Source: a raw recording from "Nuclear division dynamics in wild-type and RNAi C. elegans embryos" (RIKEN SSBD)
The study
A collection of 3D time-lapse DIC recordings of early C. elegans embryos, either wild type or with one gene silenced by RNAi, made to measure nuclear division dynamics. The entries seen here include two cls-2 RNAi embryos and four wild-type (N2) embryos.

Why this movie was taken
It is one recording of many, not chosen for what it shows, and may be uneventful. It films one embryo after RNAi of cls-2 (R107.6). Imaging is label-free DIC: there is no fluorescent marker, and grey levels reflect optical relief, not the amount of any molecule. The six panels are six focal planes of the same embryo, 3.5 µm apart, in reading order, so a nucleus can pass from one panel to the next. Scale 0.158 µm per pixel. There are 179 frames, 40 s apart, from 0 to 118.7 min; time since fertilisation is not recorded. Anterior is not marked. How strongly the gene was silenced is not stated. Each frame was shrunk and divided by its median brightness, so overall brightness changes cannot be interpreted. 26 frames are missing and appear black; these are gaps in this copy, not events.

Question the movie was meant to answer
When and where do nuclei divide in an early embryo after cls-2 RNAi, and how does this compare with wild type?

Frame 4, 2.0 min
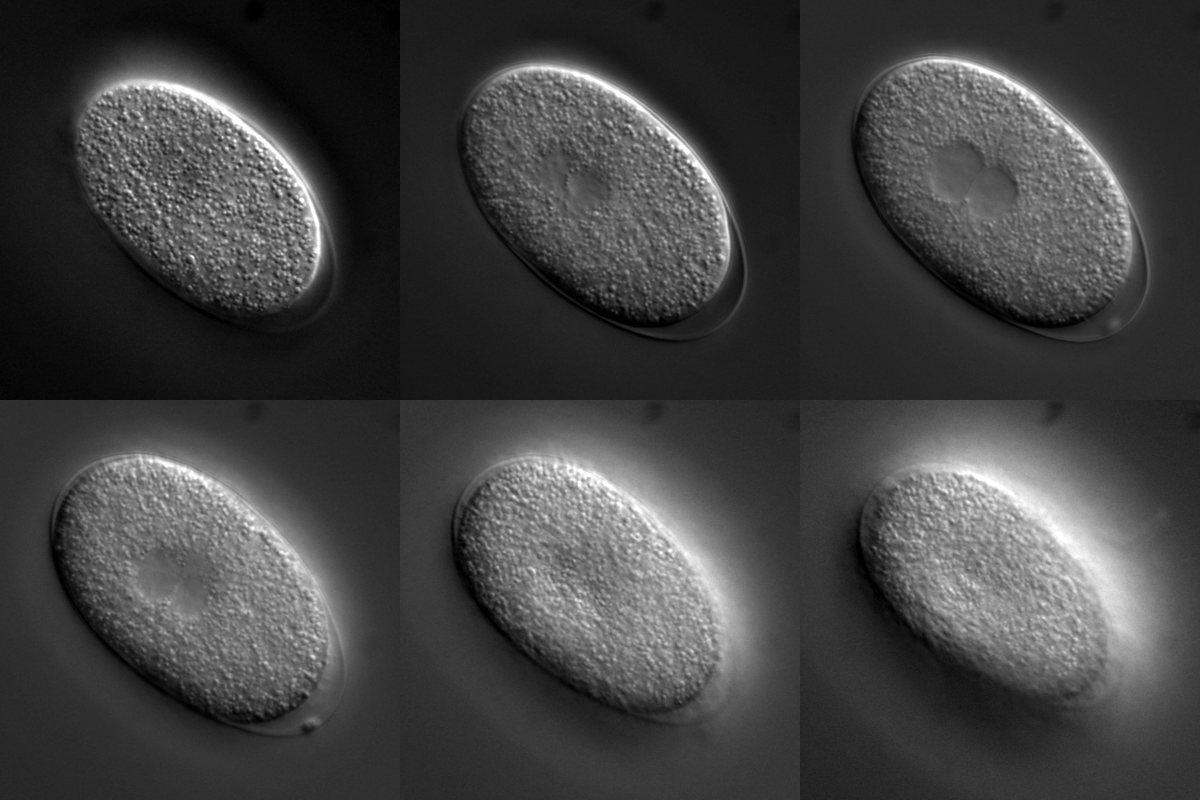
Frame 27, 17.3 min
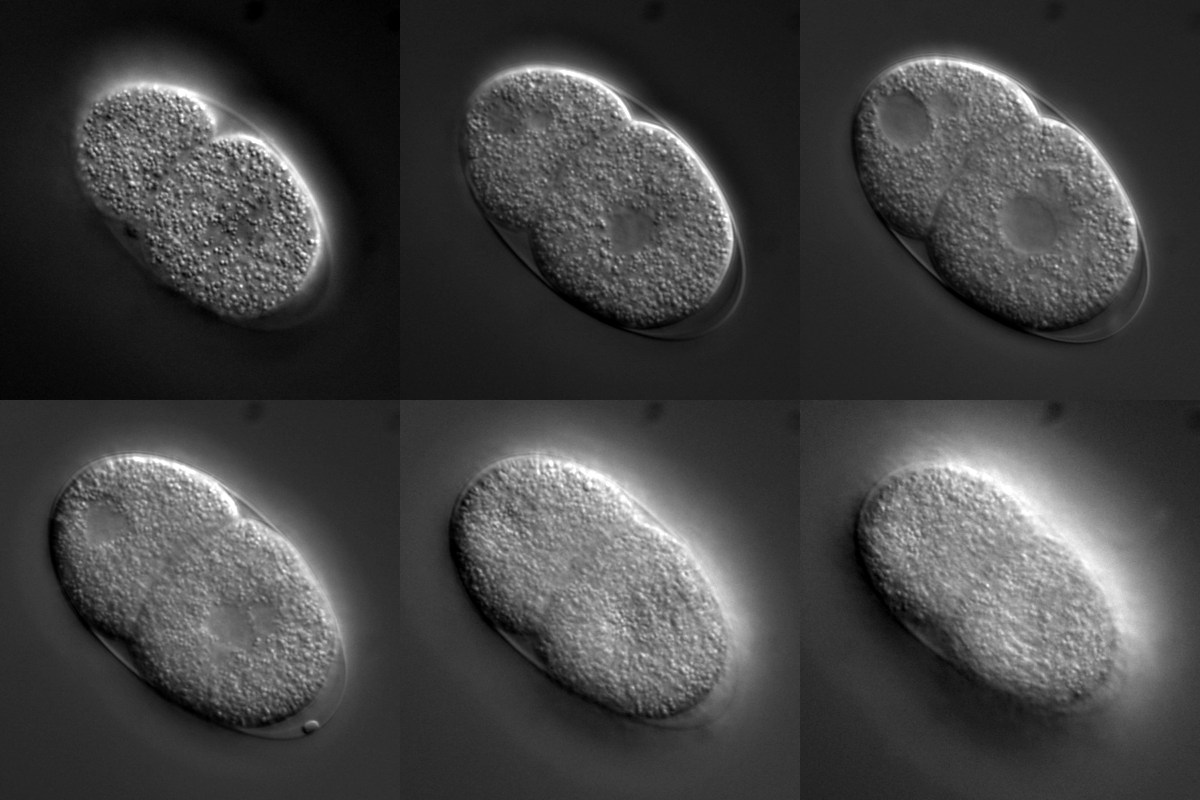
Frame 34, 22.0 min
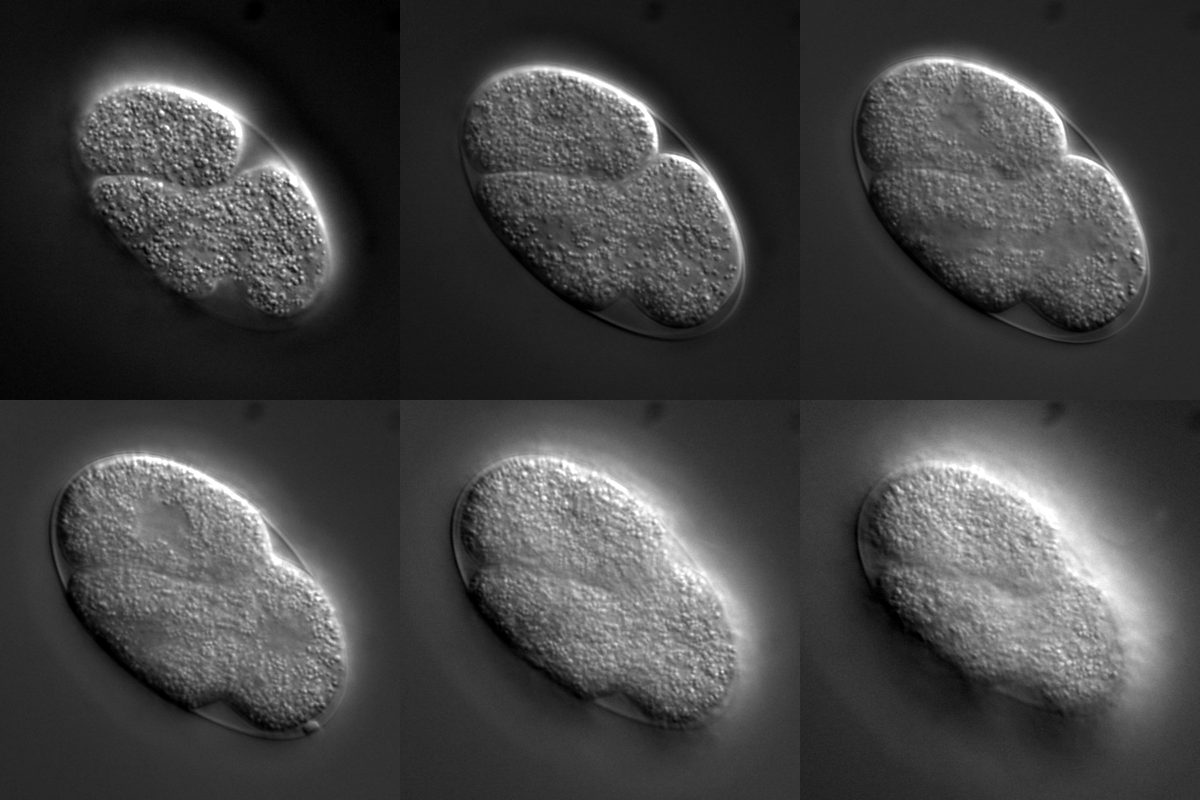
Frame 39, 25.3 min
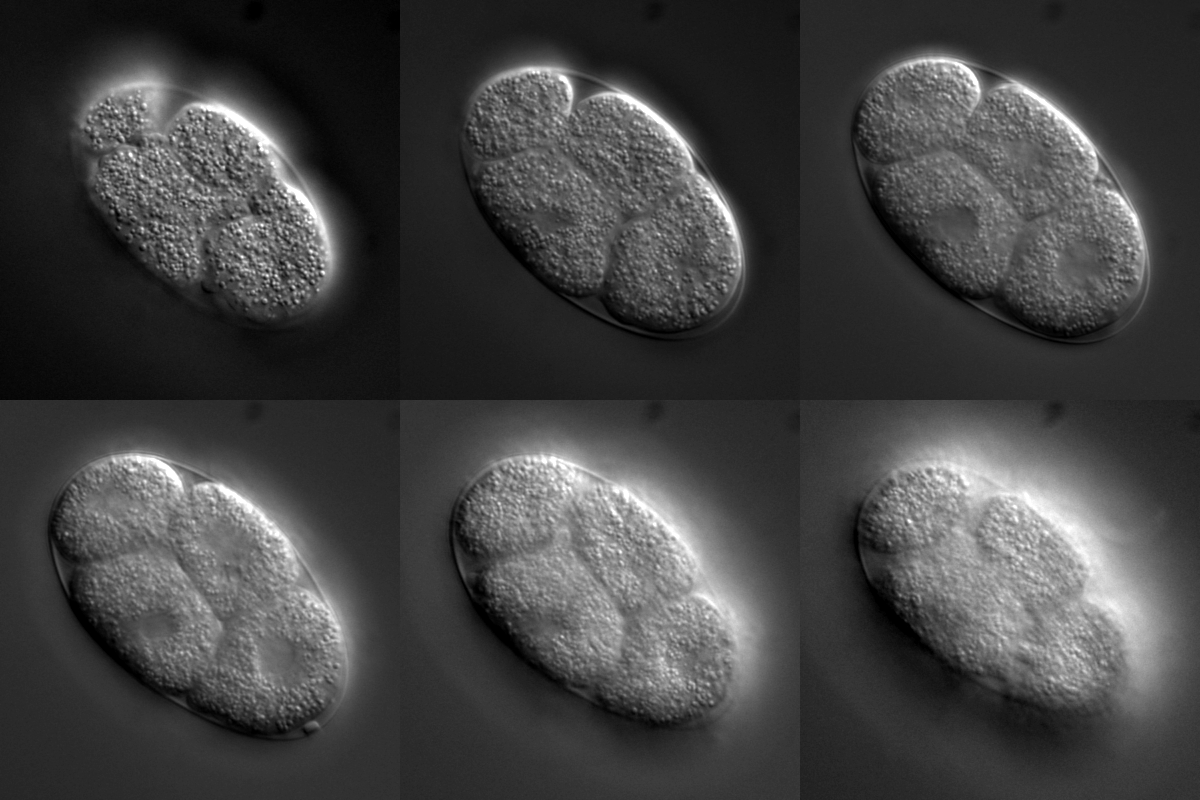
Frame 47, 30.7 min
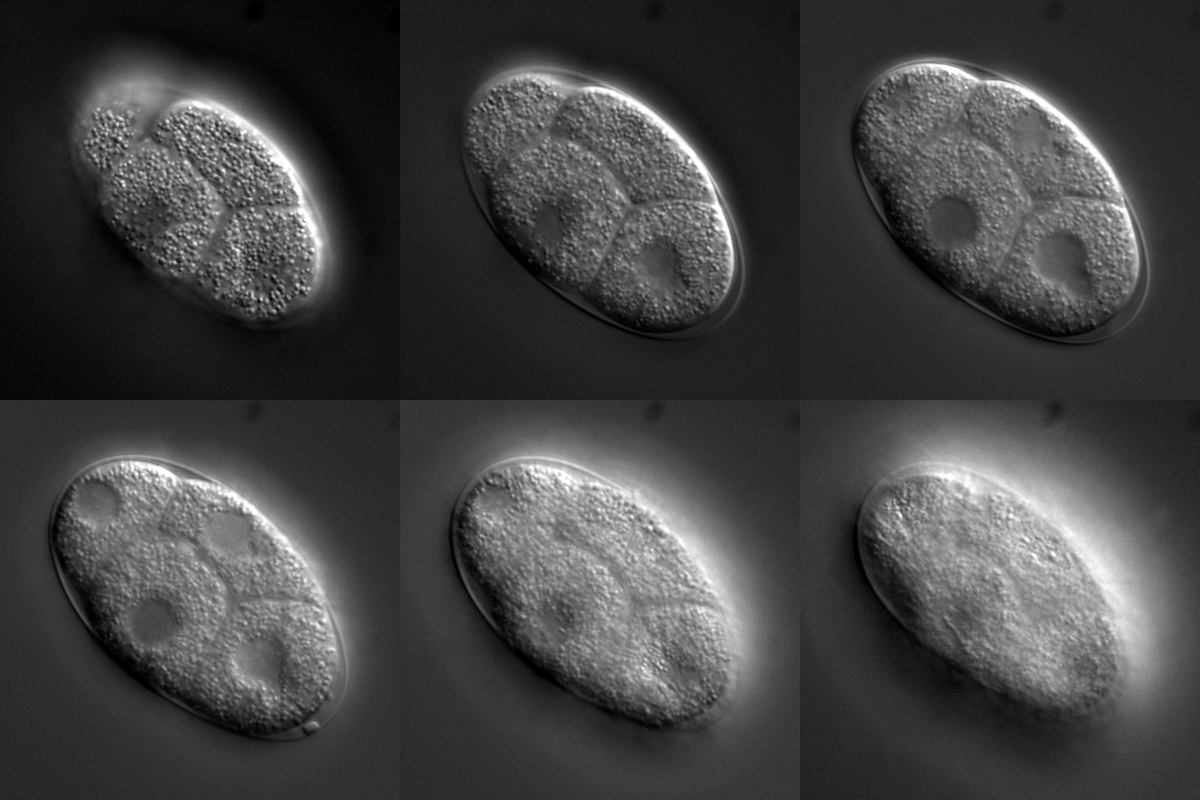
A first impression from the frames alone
AB and P1 each carry one satellite sphere of similar relative size. Seen: each cell has one extra smooth sphere against its nucleus, about 4–5 µm beside 9 µm in AB and 3 µm beside 7 µm in P1. Both last until around envelope breakdown. Known: CLASP loss can cause chromosome missegregation, and both nuclei and centrosomes scale with cell size. Inference: reciprocal micronuclei from one faulty first anaphase are likely. The similar sphere-to-nucleus ratio (about one half) could mean nuclear import scales with cell size, but centrosome scaling would look the same. Incomplete joining of the parental genomes is a further alternative. The notes say three wild-type embryos and the other cls-2 RNAi embryo lack persistent spheres.

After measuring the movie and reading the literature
Both first daughter cells carry an extra mini-nucleus
In one worm embryo treated to silence cls-2, both cells made by the first division hold a small sharp-edged extra body beside the nucleus; it looks like a mini-nucleus, but whether it contains DNA was not tested.

What was not tested comes first. There is no marker for DNA, lamina or centrosomes, the first anaphase cannot be read in DIC, and edge sharpness was judged by eye.

What is seen: after the first division of this cls-2 RNAi embryo, 2 of 2 daughter cells carry a small smooth body against the nucleus, in AB at frames 23-27 and in P1 at frames 23-31. The bodies exclude granules (texture 0.24-0.51 of cytoplasm), show nucleus-like relief in 13 of 13 hand-placed measurements, and are separated from the nucleus by a line. A blind texture search also found them. Fitted diameters average 6.0 µm in AB and 4.5 µm in P1, both overestimates, about half of the nuclear diameter. These are single planes, so projection or averaging cannot have made them.

The main rival is the centrosome, which also clears granules. Wild-type clear zones overlap the spheres in texture (0.27, 0.44, 0.47), and one relief slope (0.47) comes close. They differ in looking fuzzy and lacking consistent relief. By eye, 0 of 4 wild types has a sharp satellite, but the blind search result is missing for two of them. The two pronuclei looked equal and no third was seen, which argues against a leftover pronucleus and against unmerged parental genomes.

The best explanation is one micronucleus per daughter after faulty chromosome segregation, about 70% likely. It fits what is published on CLS-2, but the cause is inferred. The other cls-2 RNAi embryo shows only an ambiguous P1 lobe with weak, inconsistent relief (-0.29, 0.62, -0.02) and nothing seen in AB. The finding is thus clear in 1 of 2 RNAi embryos, and no claim about cls-2 RNAi in general is made.

Corrections to the first report: the size-scaling idea is not supported, as the P1 ratio varies from 0.34 to 0.62; 'reciprocal' cannot be tested; the statement that the other RNAi embryo has no sphere is too firm; and the P1 sphere is gone at frame 32, while its nucleus is outlined at frame 33.

At the four-cell stage one nucleus per cell is seen. Rejoining is possible, but small or out-of-focus fragments cannot be excluded.

The record is silent and no source paper was found. Of the papers opened, PMC10005782 is nearest: it reports segregation failure when CLS-2 recruitment is lost. What remains is a visible example, in one embryo, of an expected defect.

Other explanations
(1) Centrosomal clear zones, about 20%. For: wild types show granule-free zones beside the nucleus of similar size, with overlapping texture (0.44, 0.27, 0.47) and one slope of 0.47; P1's sphere changes side as the nucleus moves. Against: those zones look fuzzy, and their slopes are inconsistent (-0.33, 0.05, 0.47, -0.02); the spheres have a partition line, last 5 (AB) and 9 (P1) movie frames, less any black frame, and only one is seen per cell. A separate pale zone by the AB nucleus (plane 3, f26-28; plane 1, f29) may be a centrosome.
(2) Unmerged parental nuclei, about 5%. For: known when envelope removal fails (PMC7544505, abstract only). Against: pronuclei look equal, while the satellites are about half the nuclear diameter, roughly 15% by volume.
(3) Separate extra maternal pronucleus, under 5%: none visible at frames 1-8. Maternal aneuploidy could still supply the missegregated chromosomes.
(4) Vacuole or lipid body, under 5%: similar bodies in both daughters and nucleus-like relief argue against it.
(5) Nuclear import scaling with cell size: not supported as an explanation of the ratio; P1 varies 0.34-0.62, planes are 3.5 µm apart, DNA content is unknown, n is two bodies.

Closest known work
Nearest opened: PMC10005782 (passages). It says CLS-2 is the kinetochore CLASP essential for spindle assembly and chromosome segregation (citing Cheeseman 2005), and that HCP-1 mutants that cannot recruit CLS-2 to kinetochores show sister co-segregation in mitosis. Same: gene module and segregation failure. Left as new: only a visible sharp satellite in both daughters of one embryo; the passages read do not mention micronuclei.
PMC7571700 (opened, passages): cls-2 in oocyte meiosis and polar body extrusion; cites its need for mitotic central spindle stability. Differs: meiosis.
PMC7544505 (not opened, abstract): parental genomes that fail to merge stay unmixed in daughter cells. Differs: cause, and equal sizes would be expected.
PMC6505630, PMC6051344, PMC7502055 (not opened, abstracts): fate of micronuclei at the next mitosis in cultured cells. Same fate question, different system.

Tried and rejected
Texture alone as a detector: also picks up wild-type clear zones, with overlapping values. Size scaling: underdetermined. Extra pronucleus: looked for, not seen. Four-cell satellites: looked for by eye, not seen. Lagging chromatin: not resolvable. Processing artefact: these are single optical planes, not projections or averages; shrinking and median division cannot make a local body that moves across planes, and lightly smoothed crops still show it. Plane spacing and black frames can, however, affect apparent size, onset and disappearance. Not run, with no calls left: measured edge sharpness, blinded scoring, the blind search in two wild types, and a blind four-cell search.

